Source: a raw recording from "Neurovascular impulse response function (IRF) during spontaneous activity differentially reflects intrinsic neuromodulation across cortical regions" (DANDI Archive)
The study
The authors image the dorsal cortex of awake, head-fixed mice by wide-field microscopy during spontaneous activity, recording neuronal calcium, a neuromodulator (norepinephrine or acetylcholine) and hemoglobin together with pupil size, whisking and body movement.

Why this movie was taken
It is one of many resting-state recordings collected to relate neuronal activity to blood signals under varying arousal; nobody chose it for what it shows, and it may be uneventful. Female Thy1-jRGECO1a mouse, acetylcholine sensor, no stimulus. One hemisphere, front up, midline at right. Four simultaneous panels of the same field, left to right: calcium (jRGECO1a dF/F), acetylcholine (GRAB-ACh dF/F), total hemoglobin change (blood volume), deoxyhemoglobin change; brighter means more, with a separate fixed scale for each. 188 frames, 0 to 37.4 s, 0.2 s apart, each averaging two; an excerpt of a longer run, smoothed, masked in black. Single cells are not resolved; scale not recorded. In panels 1-2, vessel outlines or dimming can be artefacts. No motion or bleaching correction was added for this clip. Whisking is near its run median until about 6 s, then higher; pupil is 0.69-0.83 of eye diameter except one low value (0.54) at 19.5-21 s.

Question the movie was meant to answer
How do calcium, acetylcholine and hemoglobin signals vary over time and across cortical regions, and how do they relate to each other and to behaviour?

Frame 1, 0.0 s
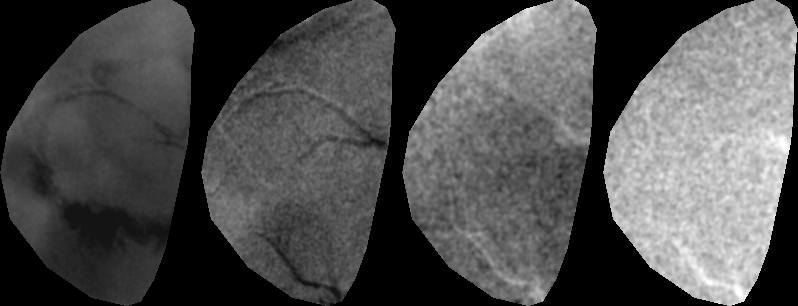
The dorsal cortex of this awake mouse is a sheet of excitatory circuits supplied by pial vessels and bathed in acetylcholine released by basal forebrain axons. Thy1-driven jRGECO1a reports calcium summed over many, mostly excitatory, neurons and their processes, while GRAB-ACh reports acetylcholine outside cells. In other work, active neurons and their neighbours dilate arterioles within about a second or two, so blood volume rises and inflowing oxygenated blood washes out deoxyhemoglobin; acetylcholine rises with whisking and pupil dilation and may also act on vessels. With no stimulus, the recording asks how these signals follow spontaneous changes in arousal.

At the start, the cortex looks relatively quiet: jRGECO1a is below baseline nearly everywhere and lowest posteriorly, probably near visual and retrosplenial cortex. The jagged outline of that posterior band also appears in another recording of this mouse, so its shape belongs to the preparation and only its brightness can report activity. Acetylcholine is slightly below baseline and fairly even; dark lines lie along veins, probably from hemoglobin absorption that remains although green fluorescence is corrected for it in a published system of this kind (PMC11177117). Blood volume is lower in central and medial cortex than frontally, while deoxyhemoglobin is high throughout and strongest along large vessels, probably draining veins. That pairing fits weak oxygenated inflow, perhaps after a lull, but one frame cannot show what preceded it. Whisking is near its median, so the animal is awake without marked movement.

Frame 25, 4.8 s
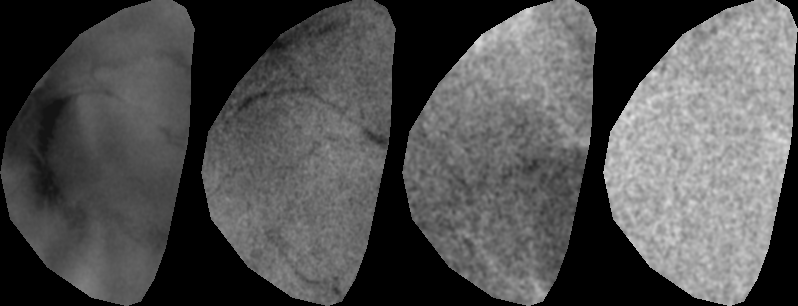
The cortex is cycling through brief regional bouts of activity, and its vessels seem to follow. Summed calcium rises and falls frontally within about a second at a time (up at 0.8, down at 2.2, up at 2.6, down at 3.0 s), posterior cortex fires a bout at 2.2 to 2.8 s, and frontal and lateral cortex flare together at 4.0 s. By 4.8 s the lateral patch, probably somatosensory, is among the quietest regions. The jagged posterior band darkens when calcium is lowest, near 0 to 1 and 3.2 s, and fades when posterior cortex is active; its shape is fixed, so its depth probably exaggerates a real local drop.

Blood volume climbs frontally from about 1.6 to 2.6 s, about a second after the frontal calcium rise, then extends caudally, where it is highest near 3.4 s, about a second after the posterior bout. Deoxyhemoglobin drops frontally first and reaches a cortex-wide low at 3.8 to 4.0 s, as expected if arterioles dilate and oxygenated inflow outpaces consumption. Both partly reverse by 4.8 s, though one such sequence cannot establish cause.

GRAB-ACh dips frontally at 2.0 to 2.4 s and broadly at 3.2 s, then recovers before whisking increases. Acetylcholine release may have paused, but greater hemoglobin absorption could contribute to the dip.

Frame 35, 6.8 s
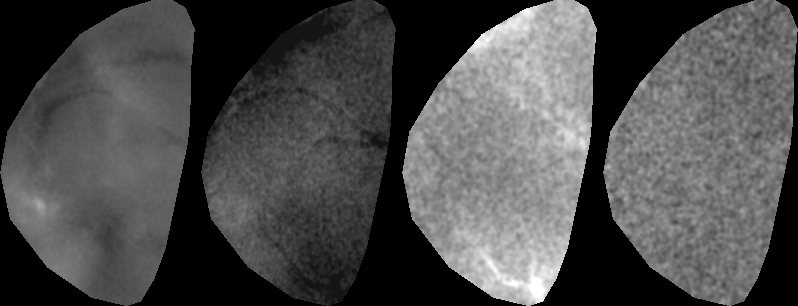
The cortex passes from patchy activity into a brief, widespread bout while its blood supply, already recovering, rises strongly. Summed calcium is low in a posterior band at 5.2 s while the lateral edge is active, then climbs across medial and posterior cortex by 5.8 s, just before whisking increases. It falls back by 6.2 s, leaving short-lived foci, first frontal, then posterolateral from 6.6 s.

Blood volume turns upward at about 5.2 s, before the broad bout, then climbs to a plateau by 6.4 to 6.8 s, strongest frontally and posteriorly. Deoxyhemoglobin drops cortex-wide only from 6.2 s. The broad bout therefore cannot have started this inflow, although it may have added to it; a slower vascular or arousal-related drive is as likely. The posterior surface vessel that stands out in blood volume is the one rich in deoxyhemoglobin at the start, so it is probably a vein, and its deoxyhemoglobin excess shrinks as inflow arrives.

GRAB-ACh brightens in medial cortex at 5.8 s, then falls as whisking begins, opposite to the usual link. The fall is deepest frontally, where blood volume is high, as in the earlier dip, so hemoglobin absorption may contribute, though reduced release remains possible.

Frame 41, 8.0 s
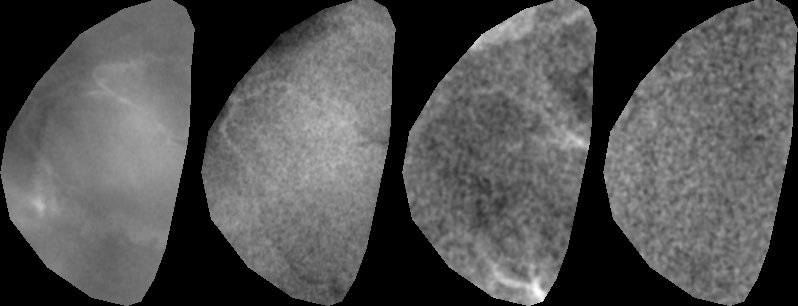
Acetylcholine now rises across the cortex soon after whisking increases, as expected when arousal recruits basal forebrain axons. In other mice cholinergic axons brighten almost as whisking starts (PMC10238096); here whisking is known only in 1.5 s averages, so the delay cannot be resolved. GRAB-ACh starts climbing by 7.0 to 7.2 s, while blood volume is still high, so falling total hemoglobin cannot explain its onset. This favours real release, although the rise by 8.0 s is probably exaggerated as blood volume falls. The frontolateral edge, where blood volume stays high, remains dark.

Summed calcium flickers through brief foci, then rises broadly in central and medial cortex at 7.8 to 8.0 s, with the posterolateral focus returning. This overlaps the strongest acetylcholine signal, but which drives which is unclear.

Blood volume falls across central cortex from 7.6 s, while deoxyhemoglobin recovers from its low at about 7.2 to 7.6 s. The earlier inflow is probably subsiding before vessels respond to the new activity. The large vessels near the midline and posteriorly stay full as the surrounding cortex empties and are poor in deoxyhemoglobin at 7.6 s, as expected of veins carrying off the oxygen-rich blood.

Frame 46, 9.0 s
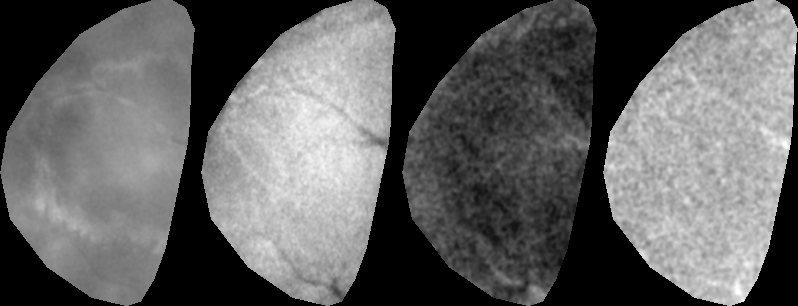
The cortical blood supply keeps contracting while acetylcholine stays high. Blood volume falls steadily across the hemisphere, last at the frontolateral edge, and deoxyhemoglobin climbs to a broad high by 9.0 s, so oxygenated blood is being lost faster than total blood. The broad calcium rise that began near 7.8 to 8.0 s brings no visible inflow within a second, although medial cortex, the most active region, empties least. The vessels may be undershooting after their earlier dilation, with local activity only softening the loss; arousal-linked constriction, known from noradrenergic signalling in other work, is also possible but unmeasured here.

GRAB-ACh brightens most by 8.4 s, then roughly plateaus. The dark frontolateral edge clears as its blood volume drops, so hemoglobin loss probably amplifies the rise there.

Calcium keeps rising to 8.8 s, strongest medially, and eases only slightly by 9.0 s. The posterolateral focus persists; the faint band running from it toward the midline lies on the fixed jagged outline, so it marks the general rise in calcium and is not evidence of activity spreading.

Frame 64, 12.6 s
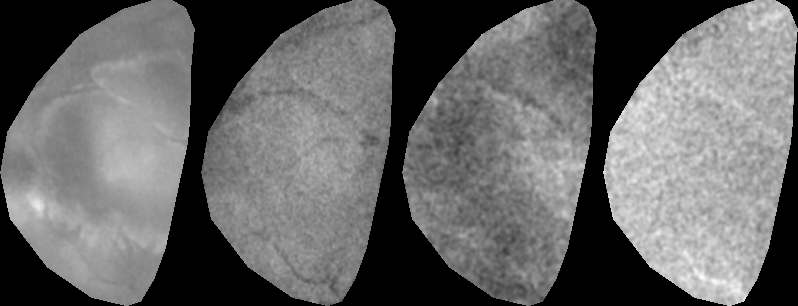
The cortex empties of oxygenated blood, then a medial-central region becomes active and blood refills it about a second later. Blood volume stays low to 10.2 s while deoxyhemoglobin peaks at about 10.0 s, especially in branches converging on the midline. These branches barely stand out in blood volume, so they are most likely draining veins carrying less oxygen. Their dark GRAB-ACh outlines appear and fade with it, pointing to absorption. Deoxyhemoglobin then falls by about 1.5 µM, to a low at 11.8 to 12.0 s, while total blood volume hardly changes, so blood is becoming better oxygenated before the cortex visibly refills.

Summed calcium builds medially from about 11.0 s to a peak near 11.8 s, dips at 12.4 s and returns more widely at 12.6 s, while lateral cortex stays quieter and the posterolateral focus persists. Blood volume rises along a medial band from 12.2 s, strongest over this active cortex by 12.6 s. Deoxyhemoglobin climbs again over the same interval, so washout from this refilling is not yet evident.

GRAB-ACh sags by 10.8 s, rebounds by 11.8 to 12.0 s, strongest medially but also frontally, then drops broadly. Release probably accompanies activity, though sensor crosstalk is possible; rising hemoglobin may deepen the drop.

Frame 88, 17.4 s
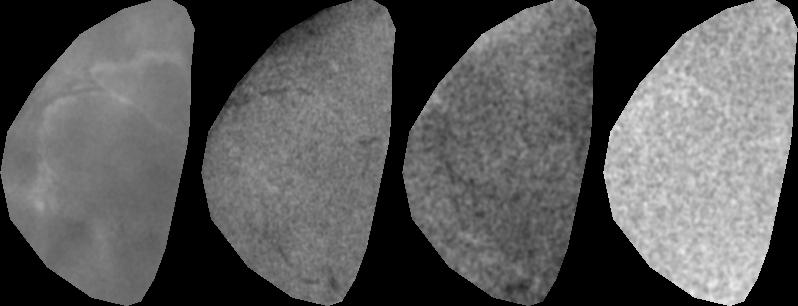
The medial bout of activity ends quickly, and the oxygenated inflow that was missing at 12.6 s now arrives. Summed calcium has collapsed medially by 13.4 s, leaving weaker posterior activity at 14.2 s. Blood volume spreads across the hemisphere and peaks at 13.6 to 13.8 s, strongest over the formerly active medial cortex, while deoxyhemoglobin drops cortex-wide to 14.2 s. The medial excess fits local vessels lagging neurons by about 1 to 2 s; the washout extends well beyond the active patch, so a wider vascular drive probably contributes.

Blood volume then falls by 14.6 s, steadies at 15.0 to 15.4 s and falls again from 15.8 s. Deoxyhemoglobin makes the matching swing, up at 14.8 s, down again at 15.4 to 15.6 s, then climbing to a broad high by 17.4 s. Calcium is subdued over this second, smaller refilling and sinks to a lateral and frontal trough near 16.8 to 17.0 s, so the vessels are cycling without a clear new neuronal drive.

GRAB-ACh is lowest at 13.4 s but recovers from 13.8 s while blood volume is still high, so absorption alone cannot easily explain the dip; release probably paused. It peaks at 15.8 s, then sags by 17.4 s although blood volume stays low, which points to acetylcholine truly declining.

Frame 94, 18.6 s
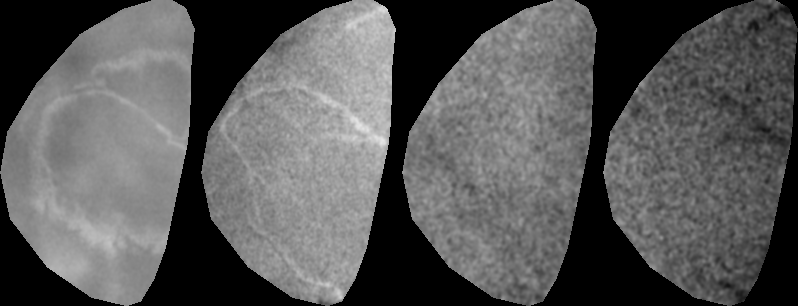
Cortical activity picks up again, acetylcholine rebounds, and the blood becomes oxygenated at about the same time. Summed calcium brightens centrally from 17.6 to 17.8 s and is broadly raised by 18.2 s. It then holds centrally while posterior cortex rises by 18.6 s. The sharp arc that brightens with it, frontally and along the posterior edge of the active region, keeps one fixed shape and follows overall calcium more than blood; it does not itself show activity travelling.

Deoxyhemoglobin starts falling by 17.8 s, no later than the broad calcium rise, and by 18.6 s is low everywhere, lowest frontally and in midline-converging vessels. Blood volume rises only modestly. The calcium rise is therefore too late to have started this washout. Its pace resembles the drop at 6.2 to 7.2 s, so it is probably another turn of a recurring vascular cycle, perhaps tied to arousal, and not an exceptional event or brain movement.

A branching posterolateral vessel is darker than its surroundings in blood volume without a matching deoxyhemoglobin mark, as expected of a constricted artery; it is bright in GRAB-ACh, probably because less hemoglobin covers it.

GRAB-ACh dips until 18.0 s, then climbs, strongest frontomedially. Release probably contributes, since blood volume is not falling, but falling deoxyhemoglobin inflates the signal along veins.

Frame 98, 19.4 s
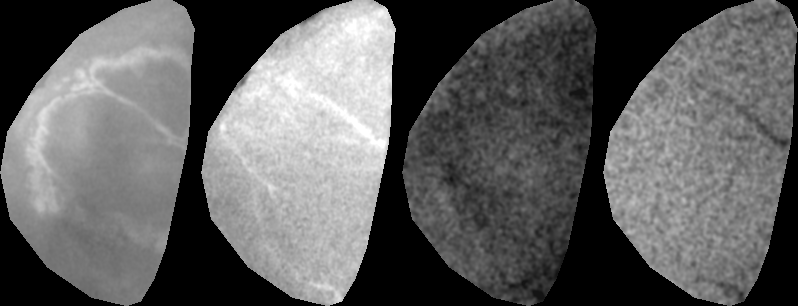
The cortex loses oxygenated blood abruptly while acetylcholine climbs higher. Blood volume holds until 18.8 s, then falls across the hemisphere by 19.4 s, at about 1 µM per second, earliest and deepest frontomedially. Deoxyhemoglobin rises over the same interval, posterolaterally first, so oxygenated hemoglobin is falling faster than total. The branching posterolateral artery stays dark against its surroundings in blood volume, about 0.2 µM below them, which favours constriction; its vessel outlines show no shift of the brain, though a pressure change cannot be excluded. The inflow suggested at 18.6 s was therefore brief. The anteromedial vessel stays well below its surroundings in deoxyhemoglobin but matches them in blood volume, so it is probably a vein still draining oxygen-rich blood.

GRAB-ACh keeps rising frontomedially at 18.8 s, before blood volume falls, which supports real release. Weaker absorption probably exaggerates the later rise, especially along vessels.

Summed calcium flares in a medial focus at 18.8 to 19.0 s, which fades by 19.4 s as posterior cortex quiets. Frontal and lateral cortex brighten instead, so activity is redistributed; the sharp arc over them is fixed in shape and overstates the change along its line.

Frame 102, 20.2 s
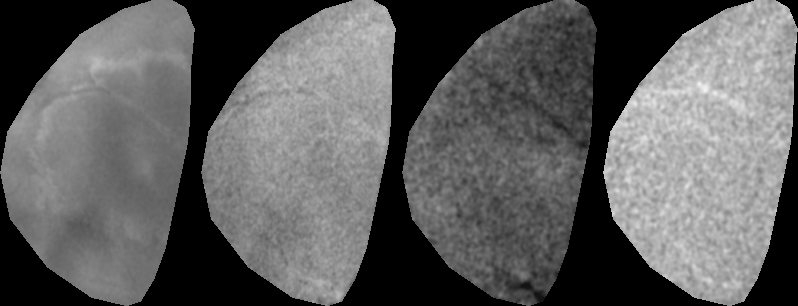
Acetylcholine peaks and then falls quickly as cortical activity subsides and blood starts to return. GRAB-ACh is highest at 19.6 s, strongest frontally, then drops across the hemisphere by 20.2 s. Release has probably waned, in keeping with the low pupil value from 19.5 s, though that isolated reading could be a blink or a tracking error. Blood volume bottoms at 19.6 s, deepest frontomedially, and partly recovers, so changing absorption probably exaggerates both the peak and the fall. The posterolateral artery loses its dark outline over the same half second, as if its constriction were relaxing.

Deoxyhemoglobin climbs to a broad high at 20.0 to 20.2 s, even as blood volume recovers. The returning blood is therefore not yet washing it out, which is the order seen in earlier inflows. The anteromedial vein loses its deoxyhemoglobin deficit and falls below its surroundings in blood volume, so the oxygen-rich blood it was draining has passed and less blood is now reaching it.

Summed calcium falls by more than half, declining centrally and, by 20.2 s, in a posterolateral patch, leaving weak medial and posterior foci. The arc fades with it, as expected of a fixed structure that scales with overall calcium.

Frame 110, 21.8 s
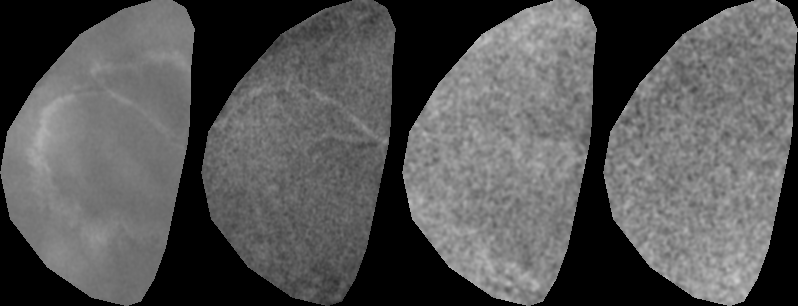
The cortex passes through a brief quiet spell, then activity recovers as oxygenated blood flows back. Summed calcium sinks to a trough at 21.0 to 21.2 s, deepest relative to its recent level in lateral and posterolateral cortex, then rises broadly by 21.6 s. Because blood volume is also rising, absorption should hide this recovery rather than create it. The arc darkens in the trough and brightens again with the recovery, following calcium in both directions without changing shape.

Blood volume climbs gradually from 19.8 s, then faster after 21.2 s. Deoxyhemoglobin peaks at 20.8 to 21.2 s and drops cortex-wide by 21.8 s, most strongly frontally and least posteriorly, so the washout missing at 20.2 s has arrived. It nearly coincides with the calcium recovery, and refilling began more than a second before it, so that recovery cannot have triggered the inflow. Relaxation of earlier constriction as arousal ebbs may contribute, though this is a guess.

GRAB-ACh falls until 21.2 s, then levels off while blood volume surges, so absorption alone fits poorly and acetylcholine release probably waned. Its bright midline-converging veins at 21.8 s accompany their falling deoxyhemoglobin and are probably a hemoglobin artefact.

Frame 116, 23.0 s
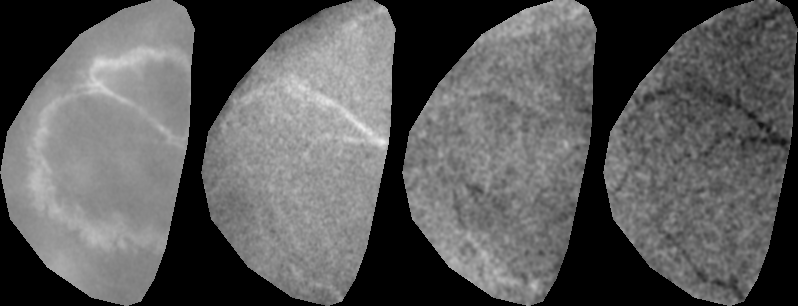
The cortex becomes more active and acetylcholine release resumes, while oxygen-rich blood from the inflow reaches the draining veins. GRAB-ACh climbs frontomedially by 22.0 to 22.2 s, with blood volume still high, then across the hemisphere by 23.0 s. Real release is therefore likely, and it fits the wide pupil after 21 s; falling absorption probably exaggerates the later rise.

Blood volume peaks near 22.0 s and declines, while deoxyhemoglobin stays low, lowest in midline-converging and posterior vessels. The anteromedial vein is slightly raised in blood volume at 22.4 s yet about 0.7 µM below its surroundings in deoxyhemoglobin, as expected while it drains oxygen-rich blood. Its brightness in GRAB-ACh follows this, suggesting a hemoglobin artefact.

Summed calcium roughly doubles, rising broadly. The arc sharpens in place with it, and because its shape is unchanged it gives no sign of activity spreading.

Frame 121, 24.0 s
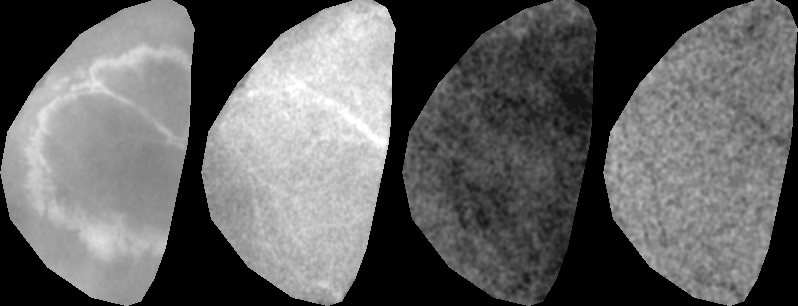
Acetylcholine surges to a plateau while the cortical vessels lose oxygenated blood. GRAB-ACh climbs across the hemisphere by 23.6 s, strongest frontomedially, and stays there to 24.0 s although blood volume is still falling. Weaker absorption should have kept raising the signal, so release has probably stopped growing, but no clear decline is visible yet.

Blood volume falls steadily, deepest frontomedially, while deoxyhemoglobin rises from 23.4 s, posterolaterally before frontally. This repeats the pairing near 19.4 s. Its recurrence at a more gradual pace makes a one-off movement unlikely and keeps arousal-linked constriction plausible, although simple subsidence of the last inflow would look similar. Midline-converging veins are still far below their surroundings in deoxyhemoglobin at 23.6 s and by 24.0 s have lost about half of that deficit. They rise essentially together with the tissue but swing further, as expected where venous blood is concentrated.

Summed calcium flares briefly in lateral-central cortex at 23.2 s, then central cortex quiets slightly as a posterior focus brightens by 24.0 s. The posterior focus overlaps the fixed arc, but its local change is probably neuronal.

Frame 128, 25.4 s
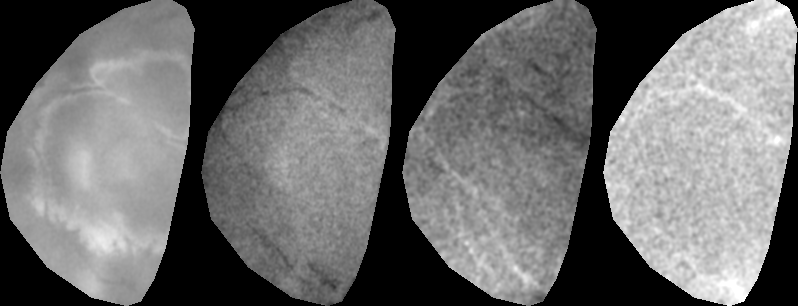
The cortex fires a strong posterior bout of activity, and its blood supply begins to refill there while acetylcholine falls. Summed calcium flares in the posterior focus from 24.2 s and stays strong to 25.0 s. It then weakens as a lateral-central patch brightens, supporting a neuronal source on top of the fixed arc.

Blood volume bottoms frontomedially near 24.4 s, then rises by 25.4 s, most posterolaterally, about a second after the flare. Fine posterolateral vessels brighten in blood volume but not in deoxyhemoglobin, so they are probably dilating arteries. Deoxyhemoglobin still climbs, and the anteromedial vein is now high in it yet low in volume, as expected if it drains oxygen-poor blood before washout arrives.

GRAB-ACh declines by 24.8 s, before much refilling, so release has probably waned; returning hemoglobin likely deepens the steep drop at 25.4 s. A faint central patch matching the calcium focus could be local release or sensor crosstalk.

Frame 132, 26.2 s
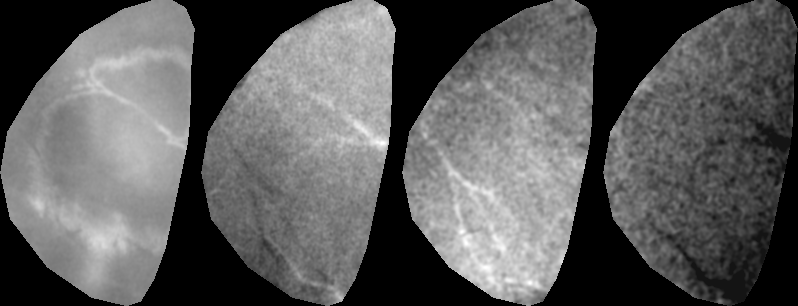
The oxygen-rich inflow expected after the posterior bout now reaches the cortex. Blood volume climbs to a posterolateral peak near 25.8 to 26.0 s, 1 to 1.5 s after the strongest calcium, with branching vessels filling brightly from the lateral edge. These stay inconspicuous in deoxyhemoglobin, which strengthens their identification as dilating arteries. Deoxyhemoglobin falls cortex-wide, and by 26.2 s it is lowest posteromedially and in the posterior and midline-converging veins, so washed-out blood is already draining. The supply therefore overlaps the active region but extends well beyond it.

Summed calcium moves from the lateral-central patch to medial-central cortex by 25.6 to 25.8 s, while lateral cortex quiets and the posterior focus weakens, then partly recovers.

GRAB-ACh bottoms near 25.6 to 25.8 s, then rises from 26.0 s, strongest frontomedially. Blood volume remains high over much of the cortex, so renewed release is likely, though slight frontal emptying may help. The bright veins track falling deoxyhemoglobin and are probably an absorption artefact.

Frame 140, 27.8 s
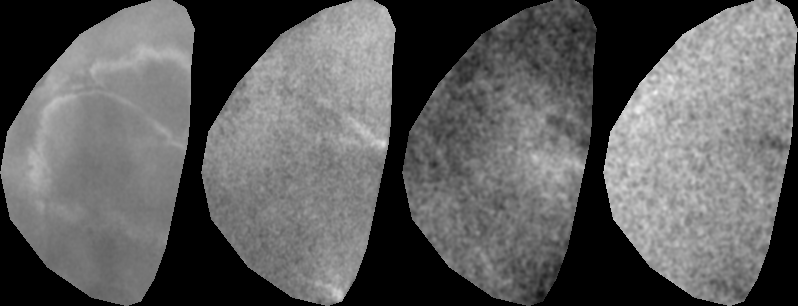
The medial cortex fires a strong, short bout as acetylcholine surges, and a local rise in blood volume follows. Summed calcium intensifies medially from 26.4 s, is near its peak from 26.6 to 27.2 s and has largely collapsed by 27.6 s, while the posterior focus fades. A medial patch of blood volume then stands out at 27.6 to 27.8 s, over much the same cortex and roughly a second after the bout was first strong. Because the surrounding cortex is emptying, this is probably local activity-driven dilation against a wider decline.

That wider decline is the posterolateral inflow subsiding: its arteries fade by 27.0 s, and frontal cortex loses most blood. Deoxyhemoglobin, lowest near 26.4 s, climbs to a broad high by 27.8 s, with no clear medial washout yet. The midline-converging veins stay below their surroundings in deoxyhemoglobin while rising with them, so they still drain oxygen-rich blood but show no separate delay.

GRAB-ACh peaks frontomedially at 26.8 s, then falls although frontal blood volume does not recover, so release has probably waned. Falling absorption likely helped its rise.

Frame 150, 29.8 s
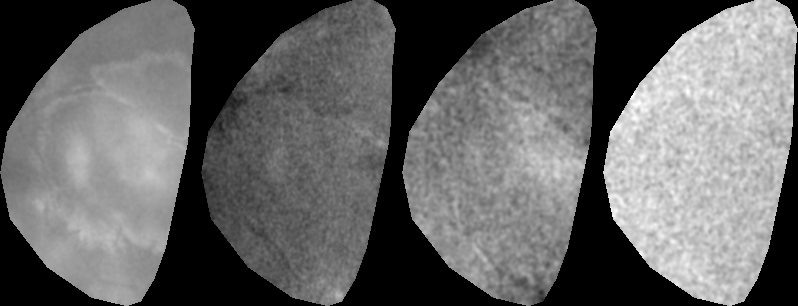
The medial cortex fires two more, smaller bouts while acetylcholine falls away, and blood begins to refill the hemisphere. Summed calcium rises medially by 28.2 to 28.4 s, dips at 28.8 s, then returns more strongly at 29.2 to 29.4 s. By 29.8 s activity also includes a lateral-central patch and posterior cortex, so several regions are active together.

The medial blood-volume patch fades by 28.8 s and strengthens from about 29.6 s, a little over a second after the first bout, which supports local neurovascular coupling. By 29.8 s blood volume rises more widely, including in a posterolateral vessel. Deoxyhemoglobin nevertheless climbs to a broad high, even medially, and midline-converging veins lose their deficit: oxygen-rich washout has not arrived, and oxygen consumption may contribute.

GRAB-ACh holds until 28.8 s, then drops, before frontal blood volume has clearly recovered, so release has probably waned, in keeping with lower average whisking from 27 s; later refilling likely deepens the fall. The overall fall while calcium rises shows that GRAB-ACh is not simply copying calcium, but the faint patch over the lateral-central focus could still be crosstalk, since in a published system of this kind jRGECO1a contributed 3 to 9% of the green-excited signal (PMC11177117), or local release.

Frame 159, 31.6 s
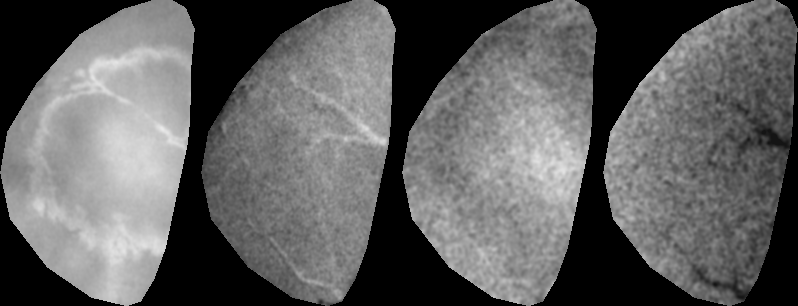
The oxygen-rich inflow missing at 29.8 s now arrives, strongest over the recently active medial cortex. Blood volume peaks there near 30.4 to 30.6 s, about 1 s after the second medial bout, and spreads posterolaterally before subsiding, with the medial patch outlasting the rest. Deoxyhemoglobin falls across the cortex by 30.4 s, then more slowly to 31.6 s. The midline-converging and posterior veins fall with the tissue but further, as expected where oxygen-rich blood collects on its way out.

GRAB-ACh is lowest near 30.2 s over the hemisphere and stays low posteriorly to 31.2 s, then climbs by 31.6 s, with frontomedial cortex leading. Average whisking is higher from 30 s, so renewed release is likely, though weakening absorption probably exaggerates it; the first frontal rise, near 30.4 s, is too small to time.

Summed calcium loses its lateral-central patch by 30.8 s and dips posteriorly, then rises broadly by 31.6 s, most steeply in posterior and posterolateral cortex and strongly in medial-central cortex. This rise accompanies the acetylcholine recovery, and shared arousal could drive both. The arc's oblique limb overlies the anteromedial vein, but like the rest of the arc it brightens with calcium.

